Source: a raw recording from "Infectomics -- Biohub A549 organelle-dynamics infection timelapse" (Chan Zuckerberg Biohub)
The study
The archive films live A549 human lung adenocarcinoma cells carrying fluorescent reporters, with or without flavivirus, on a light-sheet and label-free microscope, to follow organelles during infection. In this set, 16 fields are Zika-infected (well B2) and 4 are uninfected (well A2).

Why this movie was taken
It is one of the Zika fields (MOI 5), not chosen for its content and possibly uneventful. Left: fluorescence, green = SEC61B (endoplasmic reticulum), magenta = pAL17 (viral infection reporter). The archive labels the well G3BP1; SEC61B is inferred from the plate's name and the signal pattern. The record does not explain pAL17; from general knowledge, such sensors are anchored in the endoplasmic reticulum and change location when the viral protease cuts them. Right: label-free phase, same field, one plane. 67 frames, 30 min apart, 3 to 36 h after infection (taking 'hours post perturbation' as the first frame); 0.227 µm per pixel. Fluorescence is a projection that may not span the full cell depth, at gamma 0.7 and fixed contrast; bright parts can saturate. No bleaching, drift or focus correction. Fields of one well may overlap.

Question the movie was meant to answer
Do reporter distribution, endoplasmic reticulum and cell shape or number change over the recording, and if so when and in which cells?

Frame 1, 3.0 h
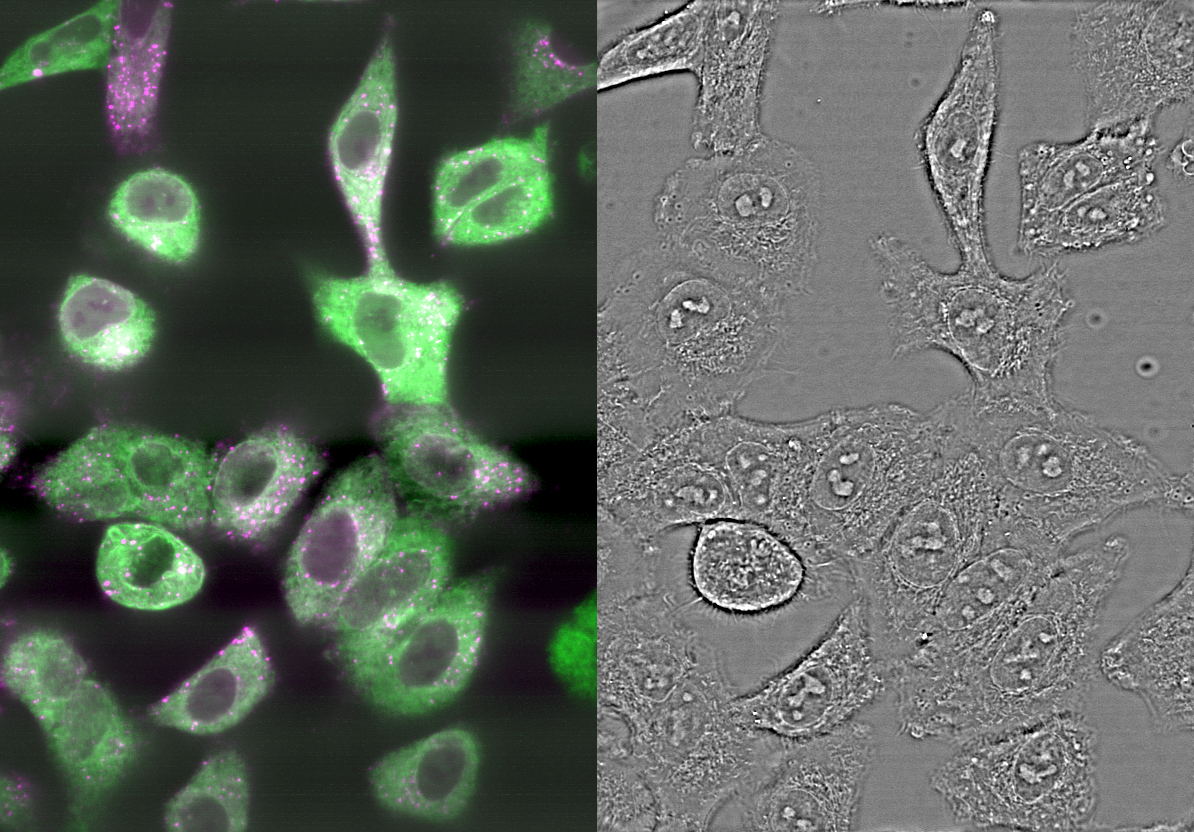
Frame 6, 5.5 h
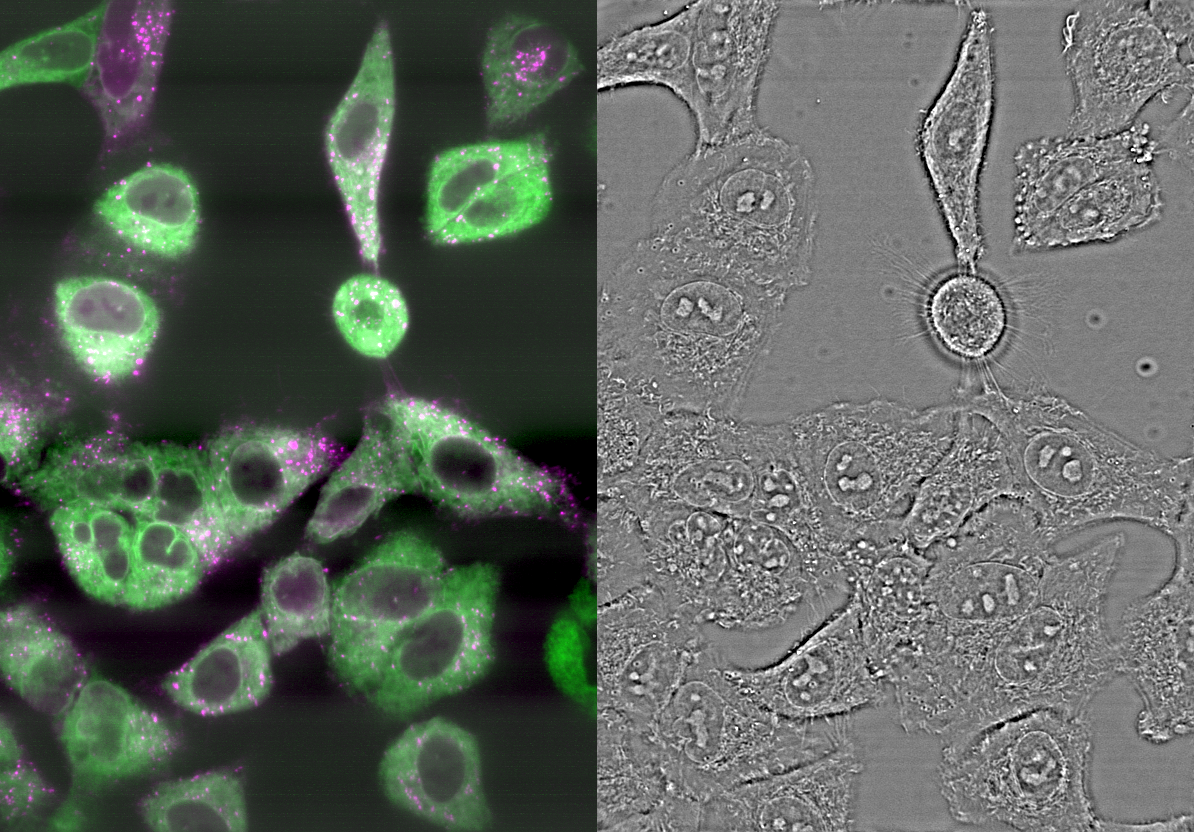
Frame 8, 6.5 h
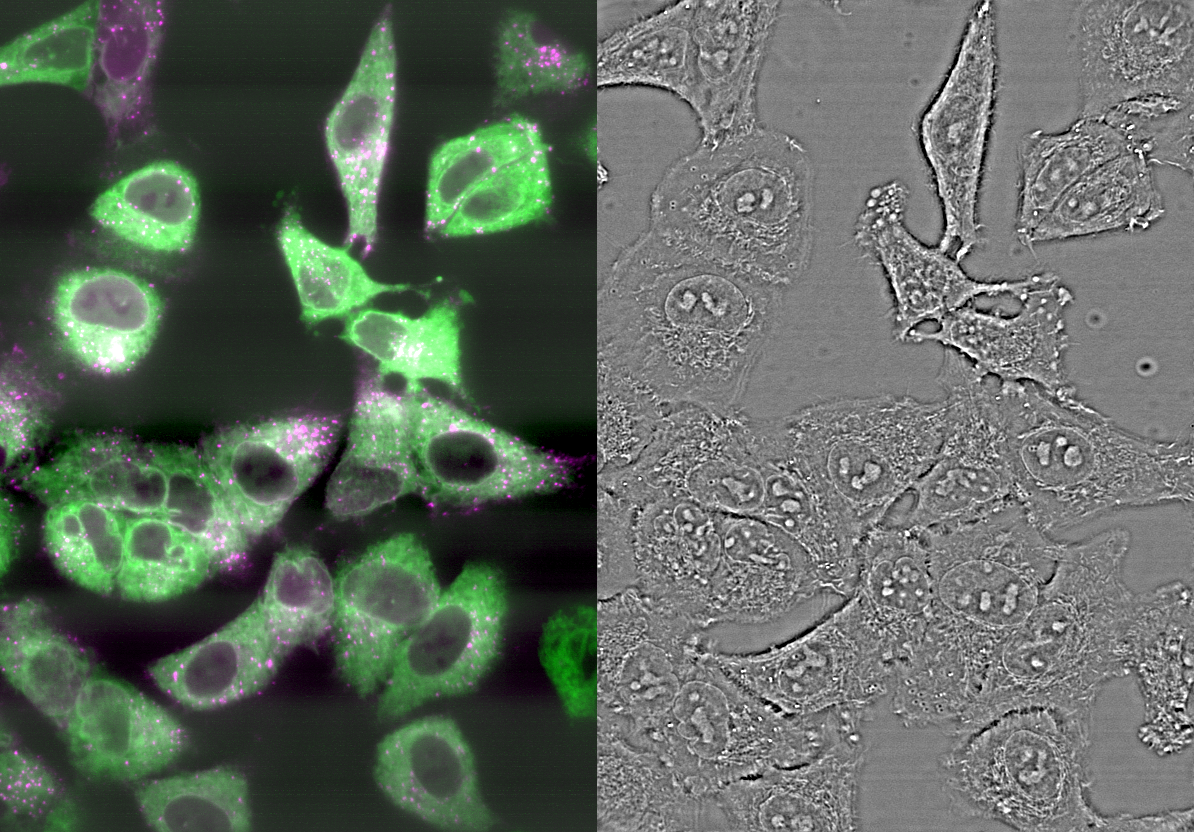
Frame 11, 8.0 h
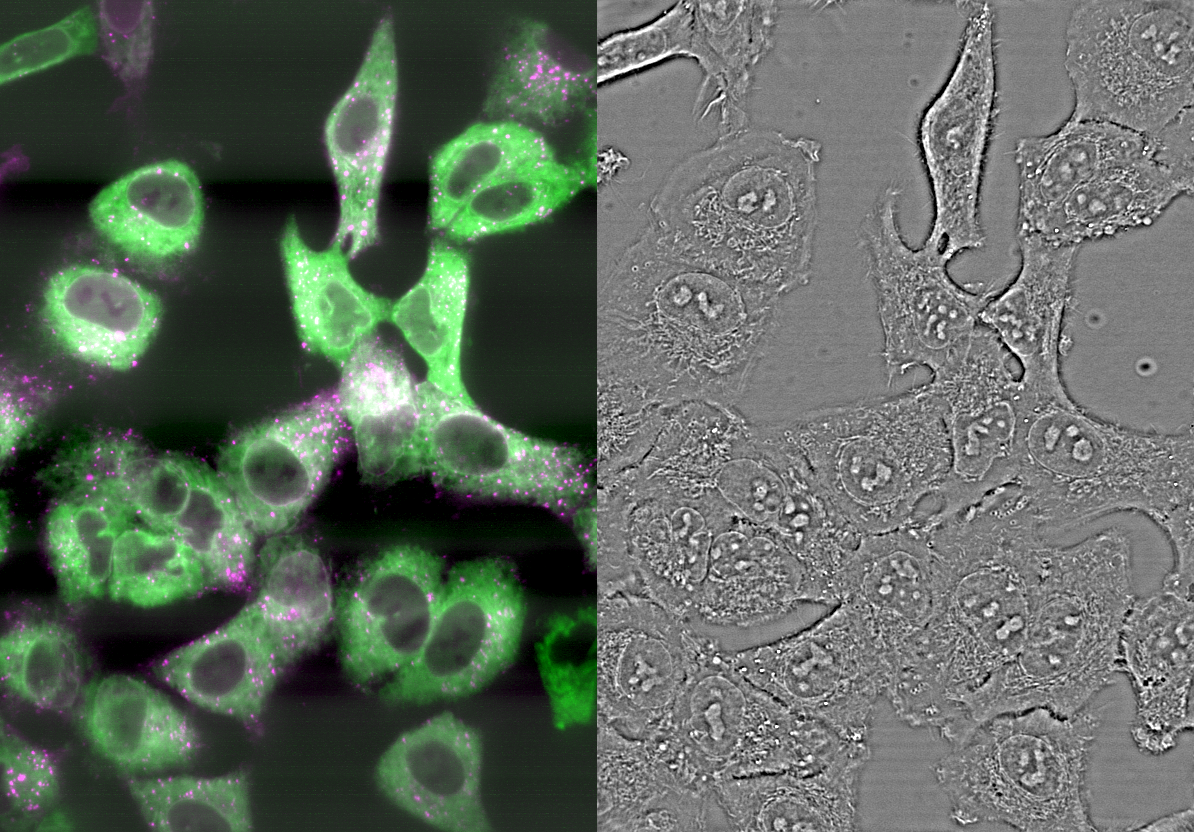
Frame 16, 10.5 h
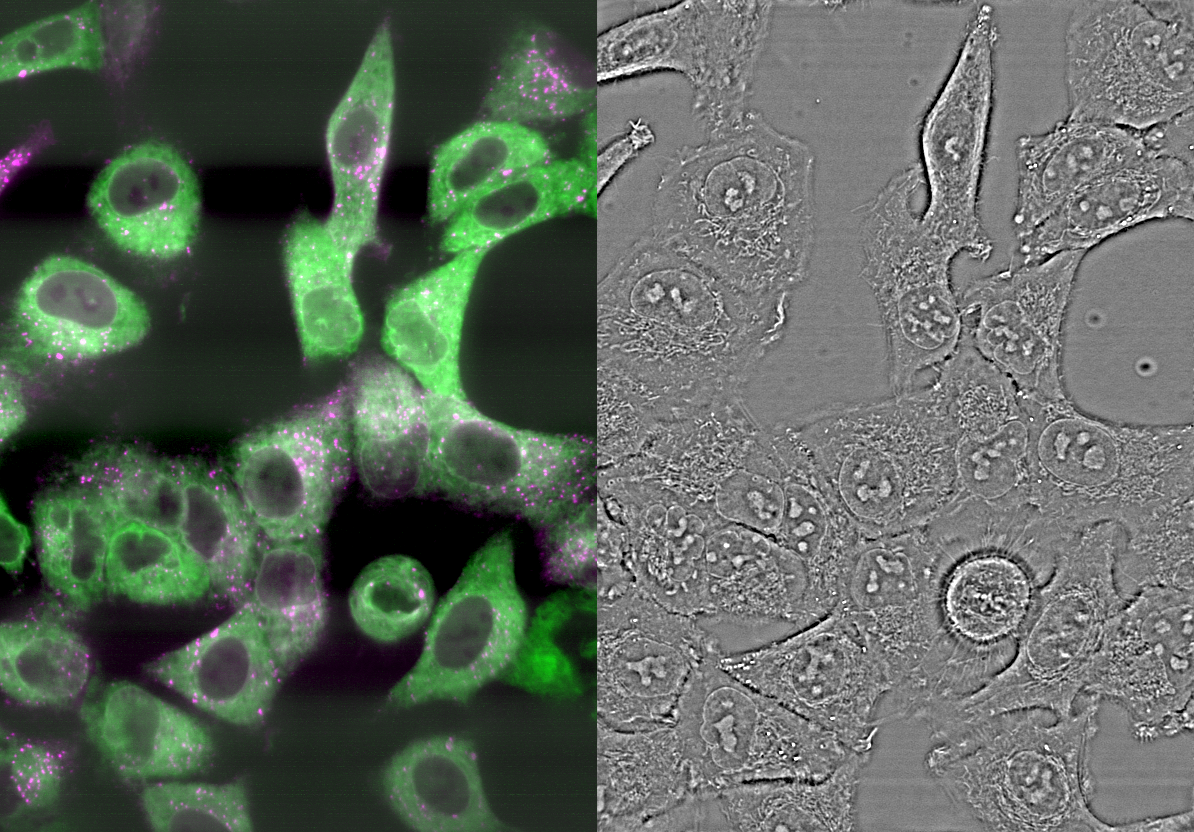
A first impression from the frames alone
Sister cells born after virus addition end in opposite reporter states. Seen: after the 4.5 h division, the nuclear pAL17 pool returns mainly to the lower daughter. From about 20 h the upper daughter's nucleus becomes one of the most pAL17-rich in the field. Its sister keeps pAL17 spread over nucleus and cytoplasm, with no comparable shift by 36 h. Two other sister pairs look concordant: the central pair (born about 6 h) both gain nuclear pAL17 and ER masses, and the infolded pair (born about 4 h) both stay poor. Known: virus was present for more than 4 h before this division. Inference: incoming genomes or early replication sites may be inherited unequally, or replication may succeed stochastically per daughter. Three pairs cannot establish a rule, and the lower daughter passes through a crowded region.

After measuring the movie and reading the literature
Zika sensor splits two newborn sister cells
Two sister cells born soon after Zika virus was added differed by 36 hours: one had the sensor in its nucleus and the other did not, as in 2 of 11 sister pairs traced, no more often than chance pairing would give.

The tests that would decide the cause cannot be run here: no viral RNA or viral protein was imaged, and the film ends at 36 h. What can be said is about the reporter, in 11 sister pairs from four fields of one Zika well.

A cell divides between 4 and 5 h after virus addition, and its daughters end in opposite reporter states. The first reader described this correctly. I followed the upper daughter through the crowded period in fluorescence and phase and saw no exchange with another cell. Its nuclear pAL17 passes its surroundings at about 18.5 h, stays on an uneven plateau until 26.5 h, then climbs to 0.72 (linear 0-1 scale) at 30.5 h, the brightest patch in the field at frame 60. The lower daughter stays at 0.12-0.17 over the last 8 h, below its cytoplasm. The two have similar cytoplasmic sensor. A nuclear reporter-to-ER ratio agrees at the end (4.5 against 1.4), although it is uneven in the upper cell and drifts up slightly in the lower. By eye only the upper cell forms a compact ER mass, but my contrast measure does not separate the two at 36 h. The early nuclear excess in the lower daughter is small.

The shift goes with infection: the one uninfected movie opened shows none, while magenta-dominated patches increase in all four Zika fields. A similar published reporter does this with dengue virus (PMC9640912); that pAL17 works likewise is inferred. The projection may miss some depth, but this is unlikely to hide a filled nucleus in a cell whose cytoplasm, ER and phase image are visible.

Is the split unusual? Seven pairs both shifted, two both stayed low, two were discordant. Shuffling gives about four or five discordant pairs (P 0.11; 0.24 within fields), so the count supports neither sister similarity nor special divergence. The fields showed no shared region.

The other discordant pair, in field_B_2_000000, whose sisterhood is inferred, hints at the reason. One cell shifts at about 22 h; the other is flat until about 31 h and then starts to rise. There, 'opposite states' looks like a long delay. The focal lower cell shows no such rise, so delay is supported in 1 of 2 discordant pairs and not in the focal one. Variable takeoff per cell is my best guess; a daughter that was never infected, or unequal inheritance of genomes, is not excluded.

Searches of open papers found no flavivirus sister-cell comparison, but cell-to-cell variability in infection is well described (PMC8402812). I rate this as a new case of a known kind.

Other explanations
1) Unequal inheritance of incoming genomes or early replication sites (about 13%). FOR: virus present before division, outcomes differ. AGAINST: 9 of 11 pairs are concordant, and 2 discordant is no more than shuffling gives (expected 3.8-4.6). The needed test (RNA FISH/NS3 after division) is not available. Not excluded.
2) Daughters infected independently after division, or L never infected (about 20%). FOR: 6 of 22 traced cells do not shift, and U's onset lies inside the 14.5-30.5 h range. AGAINST: nothing direct; the reporter cannot separate this from 1 or from slow takeoff.
3) Different host state of one sister, such as antiviral response (about 7%): untested.
4) Tracking error (about 2%): no swap seen.
5) Too little sensor, or L outside the projection (about 2%): ring pAL17 is similar, the reporter/ER ratio, which is less depth-dependent, also differs. 
6) Ordinary post-mitotic nuclear pAL17 (about 1%): control nuclei have N/C 0.21-0.80 (5 nuclei, frame 67); magenta-dominated patches go from 6 to 2 in the control but rise in all 4 Zika fields between first and last frame (1 to 10, 6 to 11, 2 to 19, 6 to 21).

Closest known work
Nearest opened: PMC9640912 (passages), FlavER, an ER-anchored protease-cleavable NLS reporter with an ER marker, filmed for 20 h in dengue-infected U2OS cells. Same: reporter goes nuclear in infected and not mock cells, ER signal increases with infection, per-cell half-times plotted (Fig. 7D by caption). Differs: dengue, U2OS; a search of its text for 'daughter', 'sister' and 'mitosis' returned nothing on lineages. What is left as new is only the sister-pair comparison (11 pairs).
PMC8402812 (opened by passages): review of infection variability, including DENV/ZIKV single-cell RNA-seq and cell state; no sister comparison in the passages returned.
PMC12197577 (opened by word search): review of live imaging of Flaviviridae; no match for daughter, sister, cell division, mitosis, heterogene.
PMC7699955 and PMC13046733 (abstracts only): hepatitis D virus spreads through cell division, limited by interferon. Unrelated virus, no sister timing in the abstracts.
PMC6299096 (abstract only): sister fates similar under cisplatin; related method, no virus.

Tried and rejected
Sister resemblance against chance: by final-state calls (16 of 22 cells shifted), 2 discordant pairs against 4.6 expected shuffling all cells (P 0.11) and 3.8 within fields (P 0.24). By an automatic onset rule, 4 discordant against 5.3 and 4.7 (P 0.41, 0.63). Neither similarity nor excess divergence is established.
The two counts disagree because the rule misses visibly shifting weak cells (bottom pair's lower cell; left cell of a pair in field_B_2_003003), so the final calls used late N/C plus images, by hand and not blinded. Two pairs in field_B_2_003002 and one cell of the bottom pair have unequal or short follow-up in places, and shuffling ignores this.
The second discordant pair is first seen as two re-forming nuclei at frame 1, so its sisterhood is inferred; without it the count is 1 of 10.
ER-contrast ratio failed to separate the focal sisters at the end. Isolated N values land off the nucleus. A first field-overlap test on phase failed its own positive control (0.11) and was discarded for the fluorescence version.

